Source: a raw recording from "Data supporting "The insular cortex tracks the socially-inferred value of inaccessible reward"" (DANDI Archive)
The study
Male mice learned that a cue predicts chocolate milkshake. On separate days the cue was given with the reward out of their reach while three, one or no other mice could get it; in another condition it was freely available. Innocuous and painful stimuli followed. The authors ask how the insula represents a reward only others can reach, and whether exclusion changes responses to pain.

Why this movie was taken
It is one of many recordings made to compare these conditions; nobody chose this excerpt for its content. Here three other mice could get the reward. Awake wild-type C57BL/6J male Cage20-M1, intermediate rank; anterior insular cortex, one-photon miniscope through a GRIN lens. GCaMP7f brightens when neurons are active. Left: fluorescence, fixed contrast. Right: same field, dF/F against each pixel's 25th percentile in the clip, -7.7% (black) to +66.7% (white). The clip is 59.7 s, 200 frames about 0.3 s apart, each averaging 3 raw frames, taken 40.1 min into 56 min. Cue times and scale are not given. The stored movie was motion-corrected and apparently spatially filtered: dF/F is relative, dark halos may be artefacts, and the view may be rotated or mirrored.

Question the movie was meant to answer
What activity, if any, do insular neurons show during this session, and where and when in the field?

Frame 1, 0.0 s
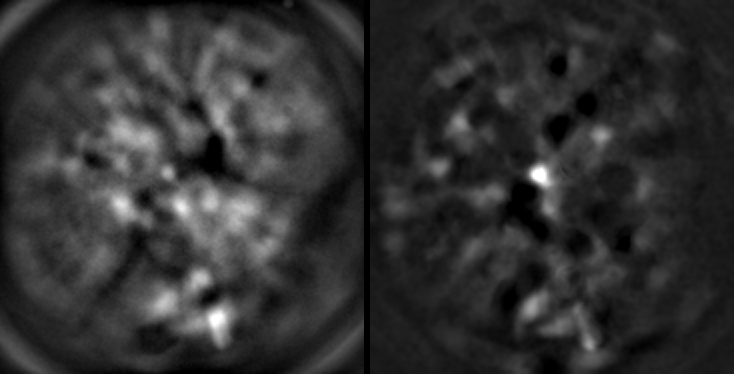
The anterior insula of this awake mouse is sparsely active as the clip opens. One compact source near the centre of the field, probably a single neuron's soma, is far above its own baseline, close to the top of the dF/F scale. A handful of weaker sources, on one flank and in a cluster near the lens edge, are modestly raised, and most of the tissue sits near baseline. GCaMP7f reports the calcium that enters when neurons spike, and because calcium is cleared over hundreds of milliseconds or longer, the bright cell fired at or shortly before this moment.

In other work, anterior insula combines taste, visceral, pain and social signals through excitatory projection neurons and local inhibitory cells; the labelled types cannot be told apart here. The dark branching tracks in the raw fluorescence are probably blood vessels absorbing light. The black patches beside active sources in dF/F could be filter halos, so I do not read them as inhibition.

The experiment asks how these neurons represent milkshake that three other mice can reach and this one cannot. With no cue times, this activity cannot be assigned to cue, exclusion or movement. What can be followed is which cells fire, and whether together or separately.

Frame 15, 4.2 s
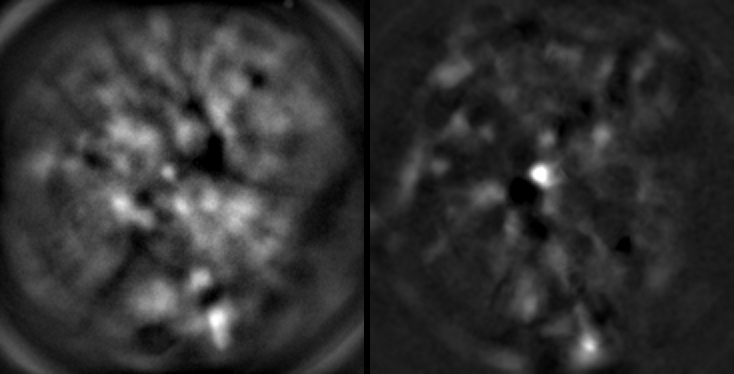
The central neuron keeps firing, or at least keeps its calcium high: it stays at the top of the dF/F scale throughout, and in raw fluorescence it is brightest near 1.5 s and only slightly dimmer by 4.2 s. GCaMP7f should decay noticeably within this time after a single burst, so repeated spiking probably sustains the signal.

Other sources follow their own timing. One near the lens edge climbs gradually over the four seconds, while its neighbour in that cluster dims and then recovers weakly as a more diffuse signal. A small source on one flank appears by 2.1 s and has almost gone by 4.2 s, a brief event, while an elongated one near that margin rises and stays up. A faint spot beside the central cell emerges last. This staggered recruitment argues against one shared population burst.

The faint spot emerges inside one of the dark patches, which lightens as it appears. That darkness was therefore probably a neuron sitting below its own baseline before it fired. Other dark patches farther from the central cell fade while it stays bright, so they are not simply its halo; changing blood absorption or slight focus drift is plausible there.

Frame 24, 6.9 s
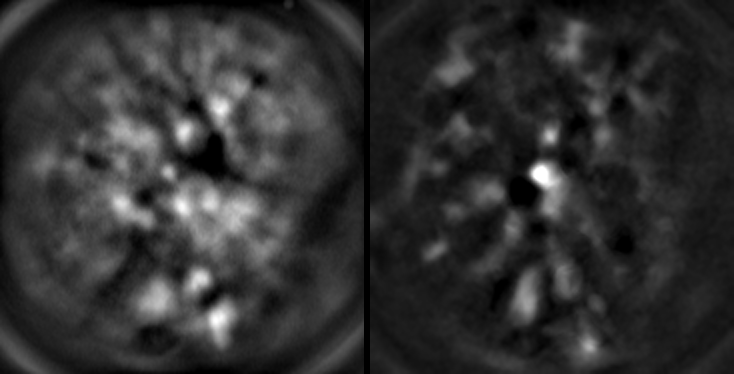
The insula becomes more broadly active, as additional neurons join while the central one stays high. The faint spot beside the central cell has been climbing steadily since about 4 s, and a small flank source appears by about 5.1 s, peaks near 5.5 s and then only partly fades. From about 5.5–6.0 s, others climb more sharply: a patch against the central cell's other side, a second flank source, and a group toward the opposite edge of the field. The elongated source near the lens-edge cluster strengthens more gradually, and a neighbour becomes distinct by 6.6 s. Several of these also brighten in raw fluorescence, so baseline division alone does not create them.

The bright lens-edge source, meanwhile, declines steadily, as expected if its firing slowed and calcium was being cleared. These cells clearly do not all follow one signal, but the movie's spatial filtering probably removes any rise shared by the whole field, so a common component cannot be excluded. The partly overlapping rises could reflect shared input, such as arousal or a sensory event, or chance overlap, and slight axial movement or out-of-focus neuropil could contribute.

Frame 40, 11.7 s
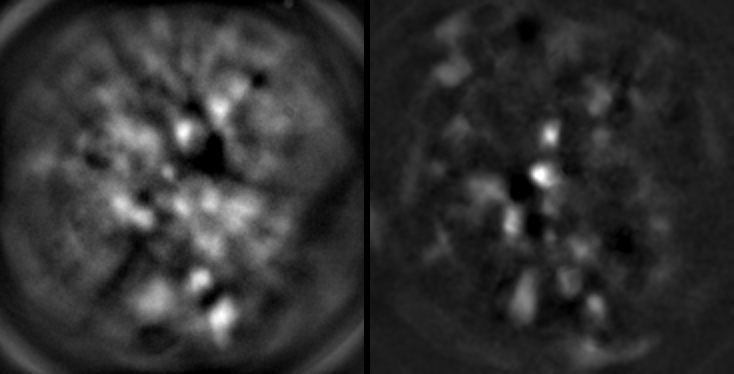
The shared rise breaks up, and the insula returns to a smaller set of active cells that keep their own timing. The group toward the opposite edge and the patch against the central cell fade over several seconds, consistent with reduced firing and calcium clearance, though an outer source next to that group rises by about 7.8 s and holds. The small flank source fires again, with a second peak near 8.1 s, and is mostly gone by 10.5 s. The central neuron stays near the top of the scale, while the spot beside it brightens by about 8.4 s and holds, now a distinct source that probably fires repeatedly.

In the lens-edge cluster, the elongated source is strongest around 7.8 s and then declines slowly, its neighbour follows near 9 s, and a third source emerges by 9.3 s and persists. Another source below the central cell rises, dips and rises again by 11.7 s, suggesting two bouts of firing. Any common drive around 6 s was therefore brief or reached only some cells. The original bright lens-edge source fades and a diffuse arc appears along the rim, so slight motion or defocus could contaminate its signal.

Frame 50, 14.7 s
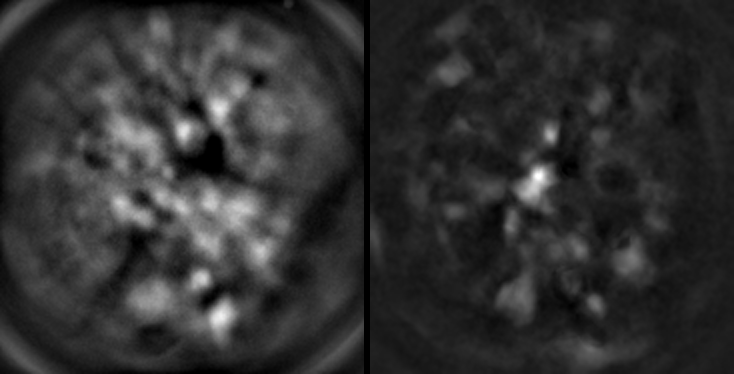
A new set of insular neurons is being recruited while others fall silent. Beside the persistently bright central neuron, a neighbour rises from about 13.2 s and is strong by 14.7 s. A source toward the opposite flank follows from about 13.8 s, and the elongated lens-edge source broadens abruptly at the end, as if an adjacent cell has joined. The first two also brighten in raw fluorescence. Their ramps over about a second probably reflect calcium building up over repeated spikes.

Meanwhile, the source below the central cell and the spot above it decline slowly, consistent with reduced firing. A small flank source rises by 12.6 s and is weaker by 14.7 s.

The new neighbour and the opposite-flank source emerge at or next to formerly dark patches. Some of that darkness may therefore have been cells quieter than their own baseline, a possibility I earlier underweighted, though fading filter halos or focus shifts remain possible. The near-coincident onsets could reflect shared input, but to few cells.

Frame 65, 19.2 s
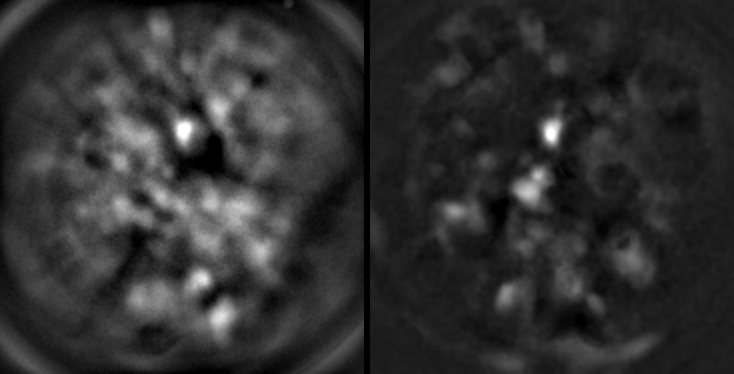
The strongest activity passes from the central neuron to the cell above it. That cell, which had been fading, starts climbing again by 16.2 s and is near the top of the dF/F scale by 17.7–18.3 s, where it stays. It also brightens clearly in raw fluorescence, so this is probably a second, stronger bout of repeated spiking.

The central neuron, high since the clip opened, dims over several seconds. That is about as slow as the earlier fade of the bright lens-edge source, so it could be firing that tapered, or calcium clearing slowly after firing had largely stopped; the fluorescence cannot separate them. Its neighbour declines less and is now at least as bright.

A flank source rises over the same period, peaks around 17.7 s and begins to fade as a weaker patch beside it lights up, perhaps a second cell. In the lens-edge cluster, the neighbour that was active near 9 s rises again from about 18.3 s while the elongated source narrows, so at least one cell there is being re-recruited. The brightening rim arc suggests slight motion or focus drift, but that would not easily explain opposite changes in adjacent central cells.

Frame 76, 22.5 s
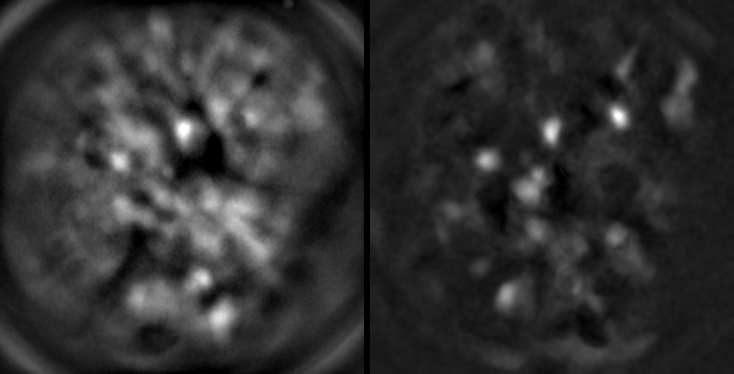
The insula recruits cells in a part of the field that had been quiet, while earlier participants wind down. A compact source beyond the cell above the centre, probably one soma, is barely visible at 19.8 s, nears the top of the dF/F scale by 21.3 s and stays there. A rise over about 1.5 s that then holds suggests a run of spikes, not one brief burst. A second source, between the central cells and the fading flank source, becomes clear by 20.4 s and is brightest at 22.5 s. Both also brighten in raw fluorescence.

A broad, elongated patch near the rim rises alongside the new cell. Its shape suggests out-of-focus cells or neuropil, so shared local input is possible, but a focus or blood-absorption change could also contribute.

The cell above the centre stays strongly active with only a slight decline, while the central pair and both flank sources fade. Where the broad opposite-flank signal wanes, a smaller spot emerges by 21.9 s, perhaps a separate cell. Activity is being redistributed, not simply increasing.

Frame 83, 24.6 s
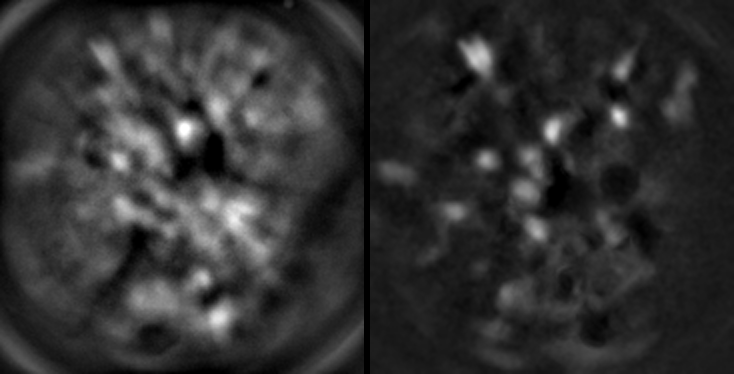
The insula's active set turns over again, now reaching cells in the outer field. A source near the rim, already modestly raised at 22.5 s, climbs steadily to become one of the strongest by 24.6 s. It also brightens in raw fluorescence, and a climb over two seconds suggests calcium building up over repeated spikes. Its streak may be a soma with a process or adjacent cells, but off-axis blur in the GRIN lens could stretch one soma this way.

Nearer the centre, the source below the central cells rises again, peaking around 23.4–24.0 s, and a weaker patch emerges above the central pair. From 24.3 s a far-margin source appears and a flank source re-brightens, so these onsets follow one another rather than forming a single burst.

Meanwhile the cell above the centre stays active, while the recently recruited compact cell and the second recruit begin slow declines at similar relative rates. The source toward the far rim and the smaller opposite-flank spot also fade, probably from reduced firing and calcium clearance.

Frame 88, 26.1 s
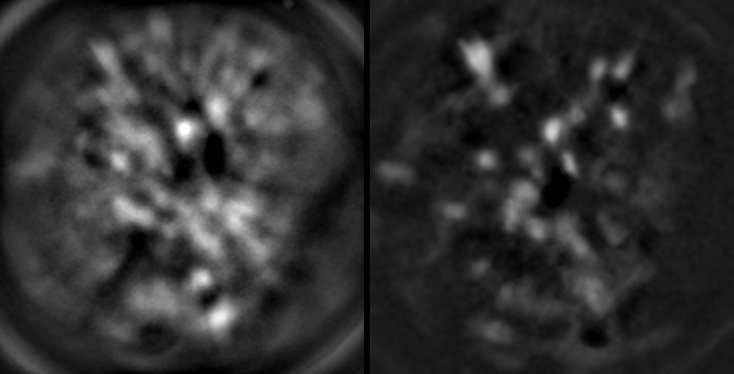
The insula recruits another set of neurons, this time several within about a second and spread across the field. A narrow source across the dark central patch from the central pair climbs steadily from 24.9 s. A patch against the central cell's other side follows from about 25.2 s, as does an elongated group farther out that extends toward the lens edge. New spots also appear beside two already active outer sources, the strong rim one and the one toward the far rim. These ramps fit calcium building up over repeated spikes, and their overlap could reflect shared input, though the diffuse group may be partly neuropil or out-of-focus cells.

A round dark patch on the opposite flank fills by about 25.5 s and is some 12% above baseline by 26.1 s, perhaps a quiet cell beginning to fire.

Meanwhile the source below the central cells, the patch above the pair and the re-brightened flank source weaken, and the compact recruit keeps declining. These opposite changes show cells switching separately, although the filtering would hide any change common to the whole field. The cell above the centre stays strongly active.

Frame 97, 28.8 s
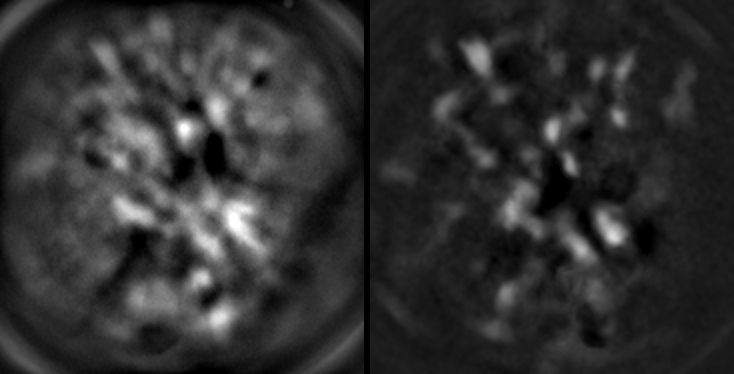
Insular activity now concentrates in one newly recruited source on the opposite flank, while much of the recent set winds down. This source sits next to the small spot that emerged there a few seconds earlier, climbs steadily from about 27.0 s and is among the strongest by 28.8 s. It also brightens clearly in raw fluorescence, so calcium is probably building up over sustained spiking. Its elongated, lobed form could be two adjacent cells. The nearest strand of the elongated group sharpens over the same period, perhaps through shared input or scattered light.

A dark patch beside the new source deepens as it rises, timing that favours a filter halo there, though it does not exclude inhibition. The round patch behaves differently: after its brief rise it sinks back to baseline over about two seconds, as a cell would after a few spikes.

Two weaker sources emerge late, one in the outer field and one near the lens-edge cluster. A faint strand joins the first to a fading flank source; it could be a neurite or a motion effect. The far-margin source fades, and the strong rim source and the cell above the centre decline slowly.

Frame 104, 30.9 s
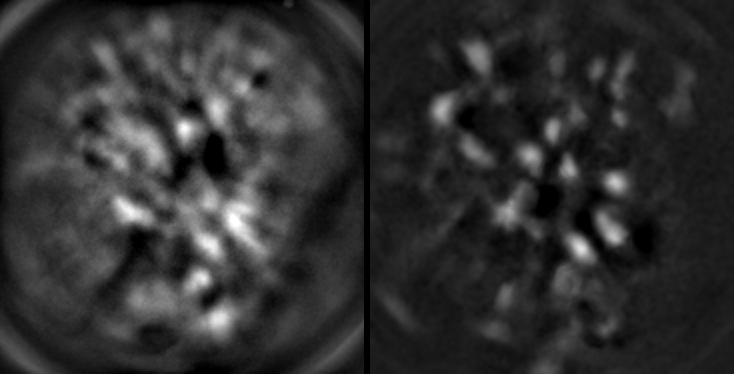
Insular activity spreads to a new set of neurons with staggered onsets. A source above the central pair climbs from about 29.1 s and is still edging up at 30.9 s, while a compact source on the opposite flank emerges at 29.4 s and is among the strongest by 30.9 s. Such ramps fit calcium accumulating over repeated spikes.

The compact source appears inside the round patch that had been dark and then briefly raised, so that darkness was at least partly a neuron resting below its own baseline. The deeper patch beside the lobed source stays dark.

The neighbouring strand of the elongated group tightens into a strong, soma-like source while the lobed source dims slightly, which argues against scattered light and for separate firing. The outer-field source and its fading flank partner brighten after 30.3 s, yet the strand between them has faded, weakening the neurite reading. Meanwhile the strong rim source and the cell above the centre keep declining.

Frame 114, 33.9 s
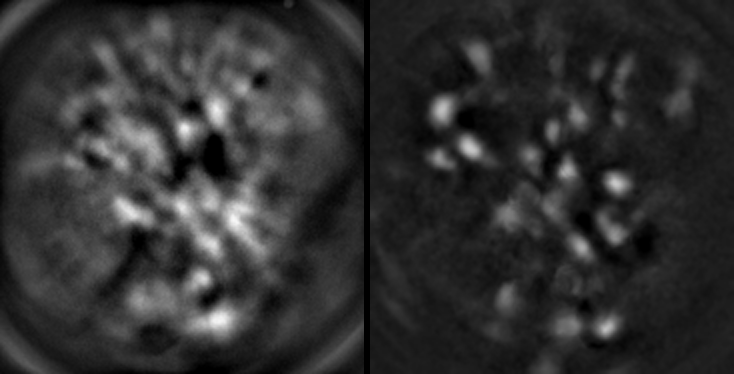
The insula recruits cells in three separate places while the recent set winds down. On the flank opposite the compact source, an already raised source brightens by 31.5–31.8 s and stays strong, and a neighbour appears alongside it, levelling off around 32.4–33.0 s. Near the lens edge, one source climbs steadily from about 31.5 s and a weaker partner joins from about 33.0 s, while another outer source peaks around 32.4–33.0 s and then fades. Each pair could share local input, but the different onsets argue against one population-wide burst.

The dark patch between the central cells fills in gradually from about 31.8 s and holds a distinct source by 33.9 s, which also brightens in raw fluorescence. It overlaps the patch against the central cell that lit near 7 s, so this is probably a neuron that fired then, fell below its own baseline and is now resuming. The patch beside the lobed source stays dark although that source is dimming, which weakens a simple halo explanation there.

The compact source stays strong, but the soma-like strand beside the lobed source declines, consistent with reduced firing and calcium clearance.

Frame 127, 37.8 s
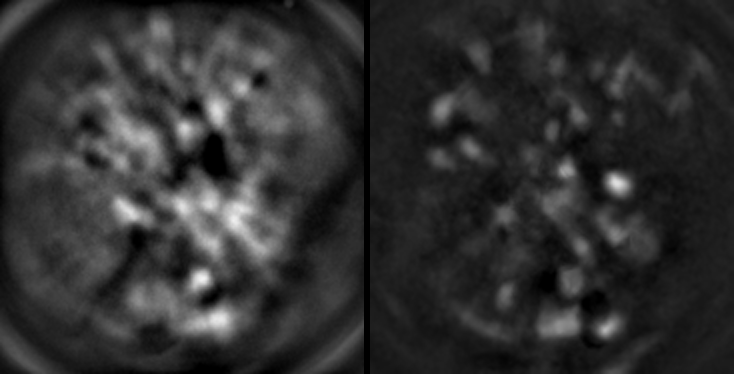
Most of the insula's recent set winds down, while the compact opposite-flank neuron becomes the strongest. It dips, then brightens again to about three-quarters of the top of the dF/F scale by 36.0 s and holds, so its spiking probably intensified, whereas the other flank's sources fade gradually, consistent with slower firing and calcium clearance. A star-shaped source sharpens around 36.0 s, then dims.

Near the lens-edge pair, a source re-emerges by 36.6 s and strengthens by 37.8 s, also in raw fluorescence. It occupies the same place and shape as the cluster neighbour that was active near 9 s and 19 s, so this is probably one neuron in a further bout. Dark patches flanking it deepen as it rises, which is compatible with filter halos. The weaker member of the pair broadens while its partner dims late, so adjacent cells again diverge.

The dark patch beside the lobed source fills by 36.0 s and is diffusely above baseline by 37.2 s; one on the other flank changes similarly. Local cells or neuropil may be becoming active, but the diffuse form, together with new rim arcs and thin outer-field strands, leaves focus or blood-absorption shifts plausible.

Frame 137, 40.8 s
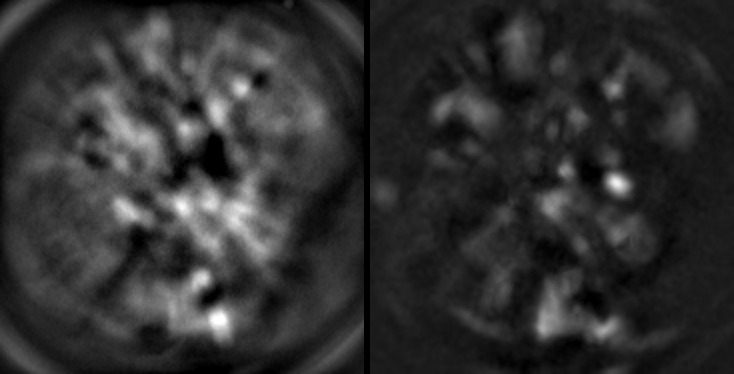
Insular activity shifts from small cell-like sources toward broader patches, while the compact opposite-flank neuron intensifies further, reaching the strongest level it has shown at about 39.3 s and staying near it, probably through repeated spiking. On the other flank, the patch beside the brightest source strengthens into a joined, bean-shaped signal by 39.9 s as two nearby sources fade; the star-shaped source also dims. A patch beside the central cells brightens gradually, and a weak spot appears next to the compact neuron from about 39.9 s.

Between 39.3 and 40.8 s, diffuse patches rise at three separate outer sites. This could reflect shared input to out-of-focus cells or neuropil, but their breadth and the growing rim arc keep a focus or blood-absorption shift plausible.

Near the lens edge, the broad source reshapes into a wedge reaching inward, perhaps as adjacent cells join. The dark patches there partly fill while signal remains in the source they flank, so a filter halo is at best part of their explanation.

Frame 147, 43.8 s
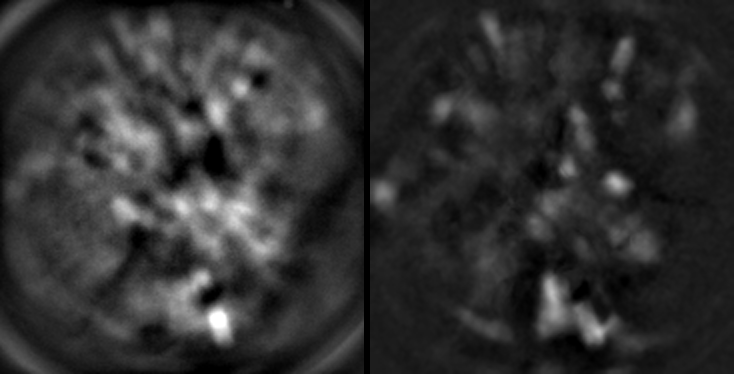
The insula's activity turns back from broad patches to narrower, more local sources, while the compact opposite-flank neuron declines. Its signal falls by about 30% over the three seconds but stays clearly raised. Fades elsewhere in this recording are equally slow, so its firing may have tapered, or may have stopped and left calcium to clear slowly. The bean-shaped signal also dims and separates into two parts.

New activity starts in sequence. An elongated outer-field source climbs from 41.4 s, a far-margin source strengthens from about 41.7 s, and a strand above the central cells becomes distinct by 42.3 s. A small spot beside the central patch, a source in the elongated group and another outer strand follow from about 43 s. This staggering again favours separate drive, though the strands could be neurites, vessel-bounded tissue or blurred somata.

Two of the three diffuse outer patches fade and the third narrows, yet the rim arc persists. This weakens a single focus shift as the cause of both. Near the lens edge, the wedge brightens most at its inner end, perhaps as one cell takes over from its neighbour.

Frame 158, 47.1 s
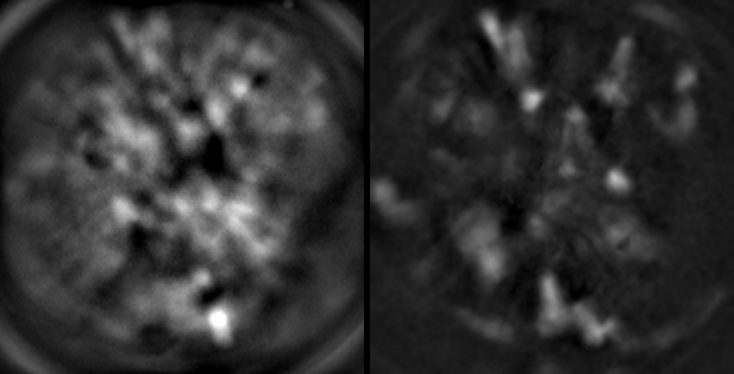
The insula recruits another staggered set of neurons. Between the lens-edge cluster and the flank opposite the compact neuron, a small source emerges by 45.0 s and grows into a broad, lobed signal, probably several adjacent cells with some neuropil. A compact source, likely one soma, is faint at 45.6 s, climbs steadily and is among the strongest by 47.1 s, as expected if calcium builds up over repeated spikes. The outer strand on that side strengthens from about 46.5 s as a parallel one joins it, so late input may be partly shared there.

The compact opposite-flank neuron keeps fading until about 45.9 s, then rebrightens by 47.1 s, so it probably resumed firing.

A dark patch beside the central strand deepens until about 45.6 s, then fills. It lies on the cell above the centre that was so active earlier, so its darkness is better read as that neuron falling quiet than as a halo of the new soma, which brightens while the patch fills. New rim arcs after 46.5 s suggest some motion or focus shift, so the late outer strands are less secure than the somata.

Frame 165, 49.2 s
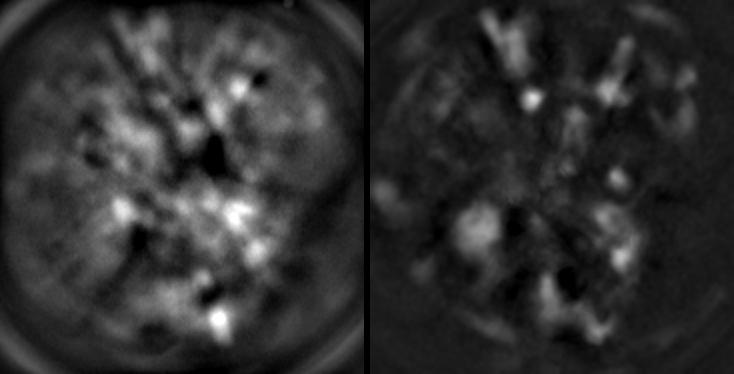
The insula switches on a pair of neighbouring sources on the compact neuron's flank, toward the lens edge. A diffuse, weakly active patch there resolves from about 48.0 s into a small source at its outer end, strong by 48.6–49.2 s, while its inner end brightens more modestly. Neither site is entirely new: the outer end overlaps the opposite-flank source of about 14–19 s, and the inner end a lobe active near 29 s, so some of these cells are probably being re-recruited. Both also brighten in raw fluorescence, so two or more cells are probably spiking repeatedly, perhaps with some shared local input.

The compact opposite-flank neuron steadily fades from about 48.0 s, so its resumed firing was brief. The newly recruited soma near the outer strands stays strong, and a source across the central strand from it strengthens. The broad lobed signal loses its outer lobe while its main body rounds up and holds, showing at least two separately active parts.

One outer strand fades while its parallel partner brightens further, so they too are separate. The far-margin and lens-edge sources weaken. A round dark patch beside the lens-edge sources deepens as they dim. It lies on the neuron that lit near 38 s, so it is probably that cell sinking below its own baseline.

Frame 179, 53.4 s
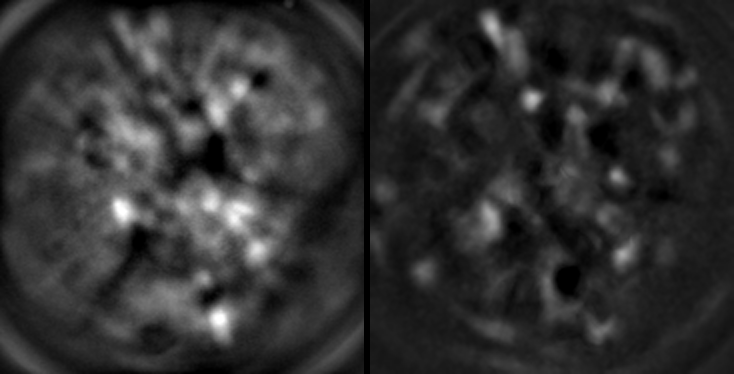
The insula settles into a weaker, more scattered pattern, as several active groups narrow to fewer cells. In the broad lobed signal, the outer part fades from about 50.7 s while a narrower source persists at its inner edge and brightens in raw fluorescence. One neuron there probably kept spiking as its neighbours or neuropil quietened. In the recent pair, the inner source fades early and the outer one later, so their firing was not tightly linked.

The soma near the outer strands stays strong, while the source across the central strand declines. Beyond that source, an outer-field patch grows from about 50.7 s. The two parallel outer strands swap: one fades after about 50 s and the other, which had been fading, rebrightens strongly from about 52.5 s. The compact opposite-flank neuron brightens modestly around 51 s and then dims, perhaps from a few more spikes.

Dark patches deepen on both sides of the central strand, one from 49.8 s and the other by 52.8 s. The first darkens as its bright neighbour fades, which argues against that cell's halo; reduced local firing or changing blood absorption remains possible. The second is again the cell above the centre, so it probably marks that neuron's quiet state. A diffuse central rise after 52.8 s is too broad to assign to a cell.

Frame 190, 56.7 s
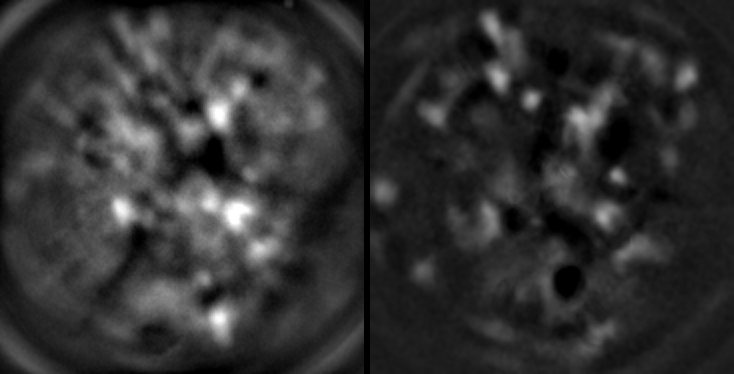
The insula becomes more broadly active again, as cells join in two loose groups about a second apart. From about 54.6 s, the head of the central strand and a slanting arm beside it brighten into a forked signal, and a new source near the outer strands, another farther out and a far-margin source also rise. By about 56.1 s, the inner member of the recent pair climbs again and an outer-field source beyond the central strand appears. The strand head, inner source and outer-field source also brighten in raw fluorescence, consistent with repeated spiking. Shared input within each group is possible, though the fork could be adjacent somata, neurites or neuropil.

Meanwhile, the soma near the outer strands weakens, and the pair's outer source dims before a broad patch spreads beside it, so its neighbours may be taking over.

The dark patch beside the strand fills by about 55 s, then deepens as the fork strengthens. A filter halo could explain the later darkening; reduced local firing remains possible.

